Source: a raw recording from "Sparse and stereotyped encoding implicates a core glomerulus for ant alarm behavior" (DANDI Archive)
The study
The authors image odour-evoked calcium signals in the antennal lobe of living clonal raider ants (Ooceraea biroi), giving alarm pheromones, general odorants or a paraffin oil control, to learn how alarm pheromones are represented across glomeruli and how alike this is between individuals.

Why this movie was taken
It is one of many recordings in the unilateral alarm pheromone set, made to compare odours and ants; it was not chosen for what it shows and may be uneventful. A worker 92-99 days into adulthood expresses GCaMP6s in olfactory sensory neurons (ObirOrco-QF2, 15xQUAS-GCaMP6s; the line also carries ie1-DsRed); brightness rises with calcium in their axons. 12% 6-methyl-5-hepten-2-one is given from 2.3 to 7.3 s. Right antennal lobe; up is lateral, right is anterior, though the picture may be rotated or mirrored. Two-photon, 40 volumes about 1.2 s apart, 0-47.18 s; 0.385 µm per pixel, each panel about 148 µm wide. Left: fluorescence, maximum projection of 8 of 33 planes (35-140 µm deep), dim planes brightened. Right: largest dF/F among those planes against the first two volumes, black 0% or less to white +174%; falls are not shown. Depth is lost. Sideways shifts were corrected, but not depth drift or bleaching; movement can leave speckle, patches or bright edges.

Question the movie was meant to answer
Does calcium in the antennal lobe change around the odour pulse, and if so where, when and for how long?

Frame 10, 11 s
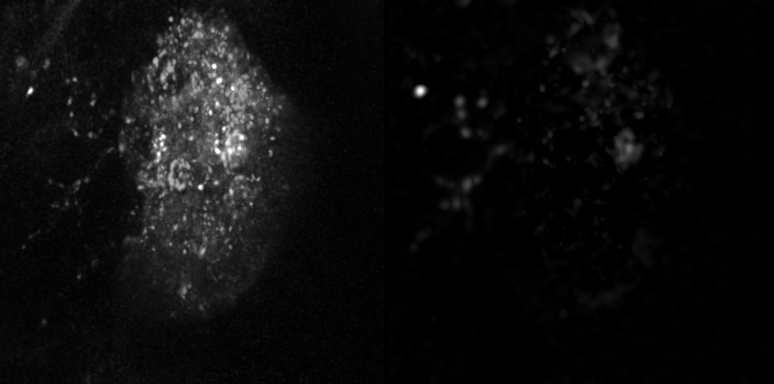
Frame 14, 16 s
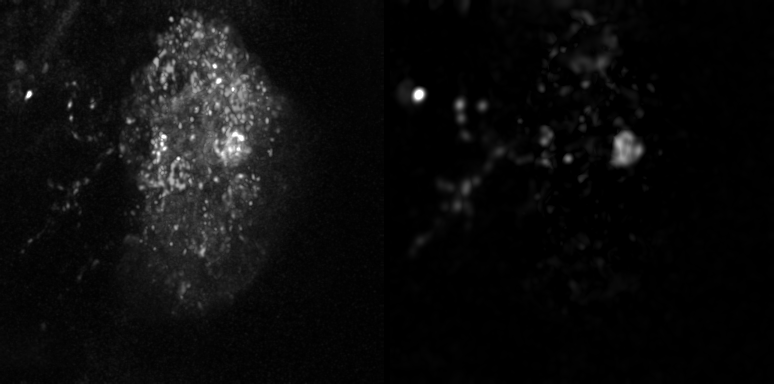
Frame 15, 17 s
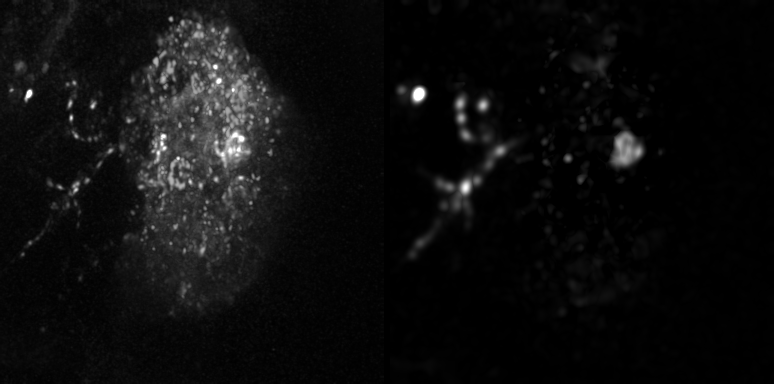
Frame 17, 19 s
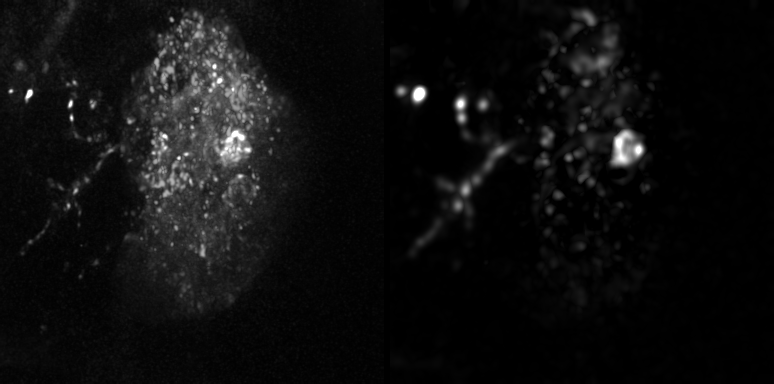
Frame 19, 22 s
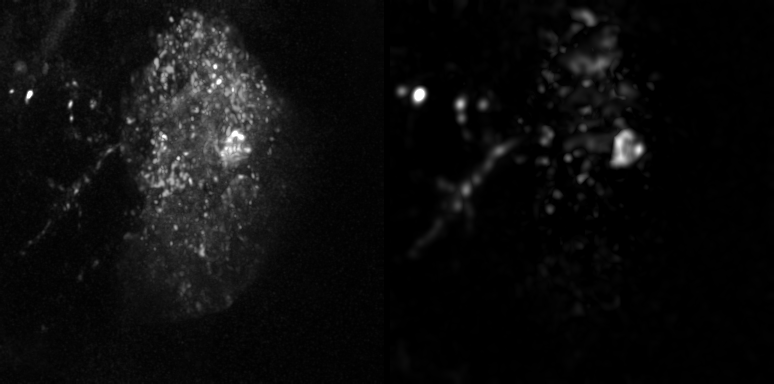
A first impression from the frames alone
Connected neurites outside the lobe brighten sharply together while the lobe is still. Seen: between 16 and 17 s the branch point, its side branches, the process leading to the lobe edge and a separate curved row of beads all more than double in dF/F. They stay bright at 18 s, and lobe speckle does not increase. Inference: a shared calcium event in one neuron or a small group is plausible, in a place where Orco sensory axons are not obviously expected. The beads resemble varicosities, so a modulatory or peptidergic cell labelled off-target is possible. Local movement into the imaged depths is the main alternative.

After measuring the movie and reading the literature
Nerve fibres beside ant smell centre fire bursts
In 3 of 4 live clonal raider ants examined (3 of 6 recordings), thin beaded nerve fibres lying beside the brain's smell centre brightened together in sudden bursts that look like calcium activity, in two of the ants clearly after the odour had ended, although which cells these fibres belong to is unknown.

The decisive test, following each process plane by plane, could not be run: only a projection of 8 of 33 planes exists here. There was also no oil control, movement record or anatomical tracing.

What is seen: beside the antennal lobe, a branched beaded process and a curved row of beads brighten together at about 17 s, peak at 18 s and fade with a time constant near 6 s. Fluorescence rises 1.7- to 2.9-fold in one volume. A bright body and a small spot join in but fade differently. A smaller rise came earlier, at 4-6 s, within the odour pulse.

Could projection or movement produce this? A thin process drifting into a sampled plane could brighten, and the lobe drifts slowly in depth. Against this, rising pixels outnumber falling ones 20.9 to 1 outside the lobe and 1.17 to 1 inside, lobe change is below typical, and a nearby neurite does not brighten. Similar lobe views recur with the process 2.4 to 17 times dimmer. One minor lobe component does track the signal slowly (r about -0.7), bead position shifts 1.9 px at frame 11, and lobe views do not fix the depth of tissue beside it. Baseline averaging affects only the dF/F panel; the rise is also in fluorescence.

Does it repeat? Bursts occur in 3 of 6 movies, from 3 of 4 ants, but in only 1 of 3 trials of the main ant. rec_15992331 is the cleanest repeat, near 36 s, with little lobe change. rec_15999954 is weaker: one event lies inside the odour pulse, one is no larger than ratios in burst-free movies, one coincides with that movie's largest lobe change. Event steps were chosen after viewing. Bursts clearly after the odour were therefore seen in 2 ants, and all 3 burst movies show some rise during the pulse, so odour influence is not excluded. Structures that start bright and fade in three movies could reflect prior activity, scan onset or bleaching.

Which cells? Untested. An off-target, perhaps modulatory neuron and Orco-positive mouthpart axons are about equally likely. The nearest opened paper shows, in larvae of this line, off-target GCaMP cells and palp axons reaching the deutocerebrum; what remains new is burst activity in adults. Pupal sensory neurons show spontaneous synchrony. The record is silent on extra-lobe activity, and the source paper could not be opened, so absence from it is not established.

Conclusion: a probable calcium burst (0.85) in extra-lobe fibres, repeating convincingly in one further ant and more weakly in another; cell type and cause unknown. Raw 33-plane stacks, oil trials and fixed-brain tracing would settle it.

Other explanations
1. Local depth movement (about 0.13 for the main event; higher for rec_15999954 frame 28, where lobe change ranks 1st of 39). For: planes 15 um apart, depth uncorrected, slow drift, projection loses depth. Against: one-signed change over about 90 um, exponential decay, similar lobe views without signal, a repeat in rec_15992331 when lobe change ranks 30th and 39th of 39.

2. Orco-positive sensory axons outside glomeruli (0.42 for identity). For: in larvae of this line palp axons run through the subesophageal ganglion to the deutocerebrum; mouthpart contact could give synchronous bursts. Against: route shown in larvae only.

3. Off-target central or modulatory neuron (0.42 for identity). For: beaded branching, co-active bright body, very low baseline; off-target GCaMP cells documented in this line. Against: those cells are in larval head tissue; no soma traced here; the bright body and spot have different decays.

4. Direct odour response. About 0.2 for the main burst, more for the early small rise. For: rises at frames 4-6 in 3 of 3 burst movies; the first rec_15999954 event peaks inside the pulse. Against: main burst about 10 s after offset, rec_15992331 burst about 28 s after offset.

5. Laser or scan-onset activation, or bleaching, for t=0 fading. Structures in rec_15996225, rec_15999954 and rec_15992331 start bright and fade. It does not explain mid-recording bursts.

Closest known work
Nearest opened: PMC13692247. Larvae of the same Orco-GCaMP6s line have off-target GCaMP cells, and palp axons reach the deutocerebrum through the subesophageal ganglion. Same: the line and a plausible non-antennal source. Left as new: activity, namely synchronous bursts in adult fibres beside the lobe. Extra or off-target labelling as such is not new.

PMC13733831 (opened, abstract only): spontaneous transients in pupal OSNs, late ones synchronous across both antennae. Same species, GCaMP6s and synchrony; differs in stage and site.

PMC11265976 (opened, passages): same adult preparation; only lobe responses analysed.

PMC5030083 (opened, passages): fly serotonergic CSD neuron of the antennal lobe, hyperpolarised by odour. Different species and an identified cell.

PMC5660842 (not opened, abstract): varicose tyraminergic fibres in honeybee antennal lobe and subesophageal ganglion. Anatomical lead only.

PMC5063964 (not opened, abstract): mosquito Orco neurons also project to the subesophageal zone, supporting rival 2.

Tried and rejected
- First glomerulus ROI was misplaced; re-measured at (238,148) in a check. It rises gradually and does not share the burst. The 'lobe ROI x1.03' control is the misplaced one, so it is a lobe control, not the responding glomerulus.
- Mapping main ROIs onto rec_15996225 worked only roughly (best r 0.66); the match to rec_15996489 was not credible. Absence there rests on viewing and pixel counts.
- Exponential fit to the bright body failed.
- A high up/down ratio is not sufficient alone: one rec_15992331 step with few pixels reaches about 4.3 (56 vs 13, frames 11-12) without a visible burst, as does the early main step at frames 3-4 (612 vs 142).
- In my first draft I said matched lobe views had the process three or more times dimmer; the lowest ratio is 2.4, corrected here.
- Plane-by-plane tracking impossible; no tool calls left for further tests.

